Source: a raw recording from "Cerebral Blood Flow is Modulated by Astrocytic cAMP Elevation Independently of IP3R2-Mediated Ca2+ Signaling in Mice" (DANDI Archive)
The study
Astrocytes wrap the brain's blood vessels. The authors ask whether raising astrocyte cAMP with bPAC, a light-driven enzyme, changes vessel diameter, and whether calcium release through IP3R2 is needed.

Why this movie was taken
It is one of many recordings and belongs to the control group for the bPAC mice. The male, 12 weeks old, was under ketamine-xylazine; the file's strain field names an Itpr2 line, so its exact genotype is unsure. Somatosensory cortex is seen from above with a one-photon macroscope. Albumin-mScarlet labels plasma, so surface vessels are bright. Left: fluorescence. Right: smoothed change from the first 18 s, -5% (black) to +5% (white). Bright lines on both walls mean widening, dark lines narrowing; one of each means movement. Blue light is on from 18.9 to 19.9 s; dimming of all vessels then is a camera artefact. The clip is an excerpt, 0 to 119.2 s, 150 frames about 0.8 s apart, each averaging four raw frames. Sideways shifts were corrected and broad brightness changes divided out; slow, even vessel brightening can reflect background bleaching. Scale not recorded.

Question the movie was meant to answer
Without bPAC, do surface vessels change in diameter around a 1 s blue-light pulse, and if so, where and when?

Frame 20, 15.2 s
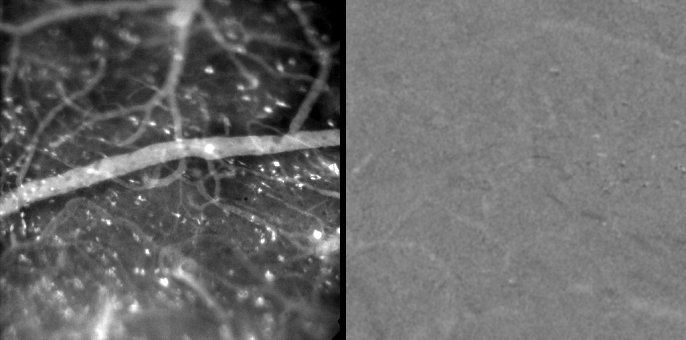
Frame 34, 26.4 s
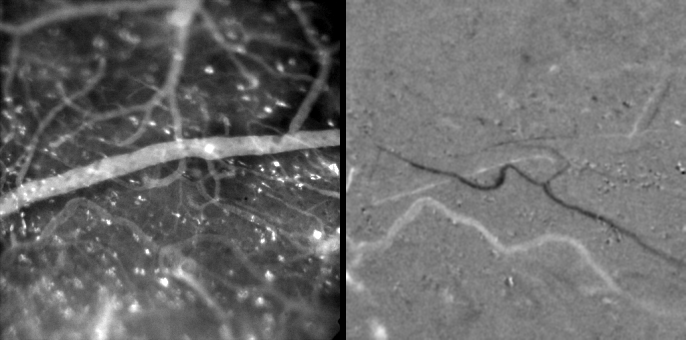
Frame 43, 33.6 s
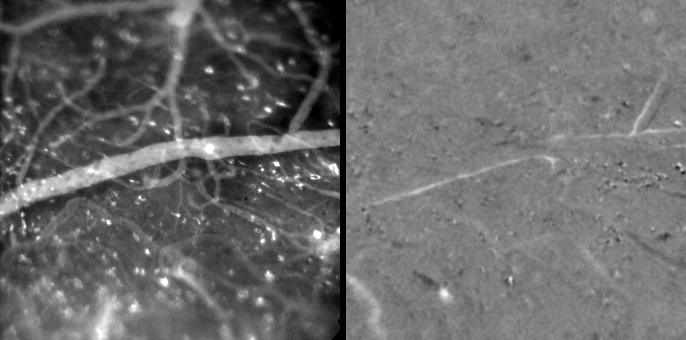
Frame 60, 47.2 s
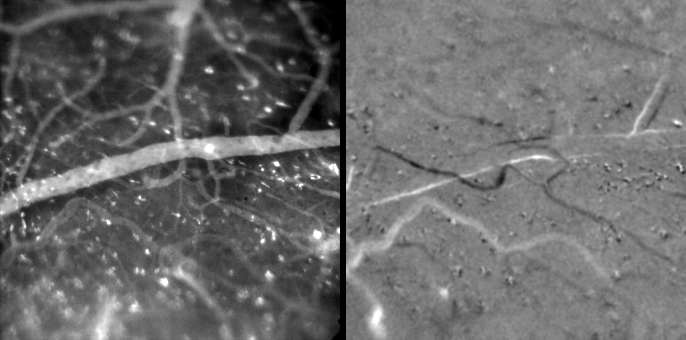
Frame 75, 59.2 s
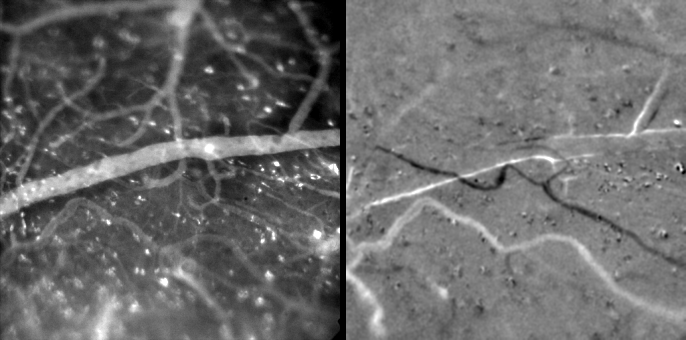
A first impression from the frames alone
Brightness changes sign at one fixed point on an apparently single vessel. Seen: the short edge end is bright when the rest of the winding vessel is dark (13.6, 26.4, 47.2, 59.2 s) and dark when the rest is near average or bright (16.8, 20.0, 40.8, 114.4 s). The change occurs at the same bend each time. Blood simply passing along one tube would not invert at a fixed place. Inference: the bend is probably a junction where a third, poorly visible vessel enters or leaves, so the edge end and the winding vessel are sister branches or alternate feeders. Red cells, or flow itself, would switch between them. The edge end also agrees with the arching vessel at most of these times but not at 114.4 s, so at least two partition points may be coupled. This is a more specific structure than the third supply suggested in the notes.

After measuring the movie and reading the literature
A short bridging vessel changes which neighbour it follows
In one recording of one mouse, a short vessel linking two others whose plasma brightness rises and falls oppositely followed one for about 45 seconds and then the other for about 45 seconds, so the place where brightness flips sign moved from one end of the short vessel to the other.

The first reader saw a vessel near the left edge invert its brightness at a fixed bend and proposed a junction with a hidden third vessel. Part of this is right.

What cannot be tested comes first: flow direction inside the short segment, and whether the vessels truly join. Both need faster line scans or a depth stack.

The 'edge end' is an outer arm along the field edge plus a short bridge from it (node B) to the bend (node A). The bridge darkens in long episodes that stop at A while the winding vessel stays near baseline. But in 3 of the reader's 4 'bright' examples only the outer arm is bright, so the sign changes at B.

A correlation map reveals the predicted third arm, running up from A. It shares the winding vessel's sign and slightly leads it. The break is not fixed. Until 45 s the bridge follows the outer arm (r 0.77) and opposes the winding vessel (-0.59); 7 of 8 bridge dips match outer-arm dips. At 50-95 s, 9 of 9 match winding dips, and sliding windows reach 0.85 with the winding vessel. Outer arm and winding vessel stay in antiphase. The uncorrected panel shows the same switch, and off-vessel points at equal distance from A do not, which excludes display processing and optical spread.

Limits: this is one bridge, in one movie, with one clear change. Of 17 winding dips in 47-107 s the bridge fell in 13, some barely. The match has faded by 102 s, and in the last 11 s the bridge opposes the winding vessel without following the outer arm. A scan of five other movies found no second case (0 of 5). A static sign break, with unmixed parallel streams, occurs in 1 of 5.

Signals run away from A along the winding vessel in about 1.3 s, so transit delay cannot explain inversions of many seconds. Because the dye labels plasma, the likeliest reading is that red-cell-rich and plasma-rich blood alternate between two streams and the bridge draws on one or the other. That is inference. The main objection is that dark bridge blood hardly enters the winding vessel; stagnation, streaming, another outlet or a depth crossing remain possible.

The source paper was unavailable and its record does not mention this. The nearest paper opened, PMC9270315, models a redundant vessel between two branches. What is left as new is a single in vivo example resembling it, worth one line-scan experiment. It says nothing about cAMP.

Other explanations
1. Vessels crossing at different depths, no junction at A: 20%. For: a larger tributary lies beneath A, and bridge blood barely enters the winding vessel. Against: three arms end within about 2 px; the dark tip curls round the apex; the whole bridge follows the winding vessel later. A depth stack is needed.

2. The first reader's fixed partition point with sister branches: 10%. The third arm is real but shares the winding vessel's sign, and the sign break moves to B.

3. Transit delay along one tube: under 3%. Bridge to winding never exceeds r=+0.37 over +/-15 frames (at 8.6 frames), while the far longer winding vessel needs only 1.65 frames.

4. Local narrowing of the bridge: 5-10%. Width and content cannot be separated in vessels this thin. Against: the outer arm leads and the change travels.

5. Artefact: under 5%. Display scaling, background division and the baseline cannot make the switch, since the uncorrected panel shows it. Light is excluded from the statistics and the first long event precedes it. Optical spread fails the distance test. Four-frame averaging and the 119 s excerpt could not create the switch, but they hide direction and limit it to one transition.

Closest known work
Nearest opened: PMC9270315 (passages), a mathematical model of two branches joined by a 'redundant vessel', where hematocrit and flow can oscillate and the connecting vessel can carry flow either way; it cites oscillations in vivo (Kimura 1996, not read). Same: two streams and a bridge. Left as new: one in vivo example, over mouse cortex, of a bridge-like vessel changing which antiphase neighbour it follows. Our fluctuations are not shown to be self-sustained, nor flow to reverse.
PMC6750893 (opened, no passage matched; abstract): in vivo and simulated cortical bifurcations.
PMC7571285 and PMC6941945 (abstracts only): unequal red-cell partition in artificial networks.
PMC10487464 (opened): same label and view, diameter only.

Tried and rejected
Whole-clip bridge v winding is only -0.25, inside the circular-shift band, because opposite epochs cancel. The surrogate test (1.89 against a maximum of 1.23 over 130 shifts; phase-randomised p=0.001) used epochs chosen by eye, so it is optimistic; the sliding windows do not depend on that choice. The first automatic detector missed A and was discarded; the windowed one ranks A first in the main movie, and its inspected hits in rec_16130159, 16130174 and 16130194 were paired walls, a crossing or no clear break; smaller hits were not inspected. The switch scan's second main-movie hit (203,175) is a weak side branch, not counted; rec_16130174's largest (158,173) is a two-walled vessel with a crossing. The scan needs strong signals and alignment, so a negative is not proof of absence. A streak below A, possibly outflow, could not be separated from sideways motion. Within 4 px of A optical spread does dominate (off-vessel r up to 0.75), so that zone is not used as evidence.

